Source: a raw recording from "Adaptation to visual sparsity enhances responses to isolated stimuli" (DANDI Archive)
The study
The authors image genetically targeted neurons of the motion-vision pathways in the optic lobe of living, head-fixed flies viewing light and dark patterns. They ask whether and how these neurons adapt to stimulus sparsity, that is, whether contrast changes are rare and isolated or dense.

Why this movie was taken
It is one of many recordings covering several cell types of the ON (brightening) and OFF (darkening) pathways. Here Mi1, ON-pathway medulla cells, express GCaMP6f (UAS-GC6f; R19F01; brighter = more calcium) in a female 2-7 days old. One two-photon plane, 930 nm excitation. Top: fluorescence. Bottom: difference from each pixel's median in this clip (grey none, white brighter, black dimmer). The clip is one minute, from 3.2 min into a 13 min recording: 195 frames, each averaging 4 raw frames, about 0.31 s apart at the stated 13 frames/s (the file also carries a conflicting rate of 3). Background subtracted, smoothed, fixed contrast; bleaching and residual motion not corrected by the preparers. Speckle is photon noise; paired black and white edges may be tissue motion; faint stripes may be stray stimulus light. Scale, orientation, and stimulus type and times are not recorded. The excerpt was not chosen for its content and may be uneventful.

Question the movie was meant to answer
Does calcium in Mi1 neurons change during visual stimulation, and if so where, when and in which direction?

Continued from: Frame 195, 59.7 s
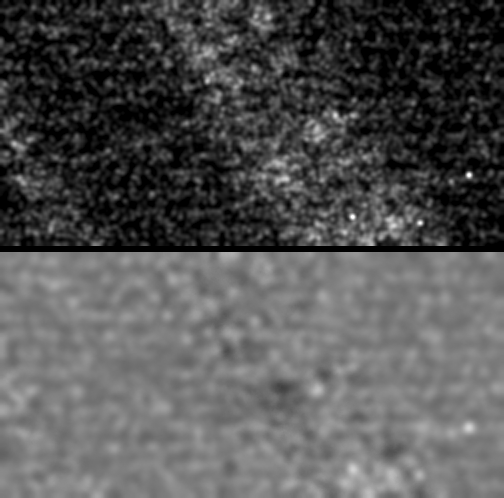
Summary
Mi1 neurons relay brightening, column by column. In other work, light reduces L1's glutamate release, which disinhibits Mi1, and Mi1 then excites T4. GCaMP6f follows the accompanying calcium.

Here the labelled arbors are mostly quiet for 19 s, apart from one lower arbor that flares at 4.3-4.6 s. From 21.5 s column-sized episodes follow one another: the upper-end arbor climbs to 24.0 s, lower clumps rise at 26.5-27.4 s, the upper end again at 29.2 s, one lower arbor at 30.8 s, two upper arbors at 31.7 s, and an elongated arbor from 35.7 to 41.5 s. The whole band is also about 40% brighter between 20 and 46 s than in the first 19 s. The lower arbor surges at 44.3-45.5 s, a broad rise peaks at 45.2 s, and all tissue is low from 47.7 to 53.2 s. Tissue-wide pulses then peak at 53.5, 55.1, 56.3, 58.2-58.5 and 59.1 s.

Local contrast, shared brightening or spontaneous activity could drive the column-sized episodes. Movement in depth probably shapes many of the tissue-wide pulses.

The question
The movie answers this partly. Mi1 signal changes mostly as increases, in the band's arbors and sometimes the side patch, lasting from under a second to about six seconds. The best evidence for calcium is where single columns rise and decay in place at a pace the indicator can follow while neighbours do not: 4.3-4.6, 22.5-24.9, 31.7-32.6, 35.7-41.5 and 44.3-46.5 s. The broad pulses at 45.2 s and after 53 s are large but less secure. Most lose more than half their excess in one 0.31 s frame, which Mi1 columns in two other flies of this study almost never do, and the separate side patch and neurites change with them. The slower elevation from 20 to 46 s could be calcium or focus drift. The low periods, 47.7-53.2 and 57.2-57.8 s, lie only slightly below the quiet start, so no clear decrease is shown. Whether any change is visually evoked cannot be answered without stimulus times; the faint stripes recur all minute and do not supply them.

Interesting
1. One compact lower arbor flares repeatedly, at 4.6, 21.5, 30.8, 44.6 and 48.3 s, several times with neighbours quiet. That Mi1 cell could see its own local contrast or be spontaneously active. Confidence is moderate that these are calcium, because the place is fixed and most decays are gradual. Mapping its receptive field, then recording in darkness, would separate the causes.

2. Columns are partly independent before 46 s, but after 53 s the upper and mid-band arbors rise and fall almost as one, at intervals of about 0.9-2 s. Fly movement, arousal or a new stimulus epoch could do this. Confidence is high in the change and moderate that movement contributes. Recording stimulus and leg movement together, with a calcium-insensitive red marker to track depth, would test it.

3. The side patch roughly doubles in several broad pulses, at 45.2, 53.5, 54.8, 56.0-56.3, 58.2 and 59.1 s, and its peak precedes that of the band at 54.8 s. If it is another layer's Mi1 arbors, compartments of these cells may handle calcium differently, though tilt of a moving tissue could do the same. Confidence is low. Sparse labelling with fast volumetric imaging of M1, M5 and M10 would test it.

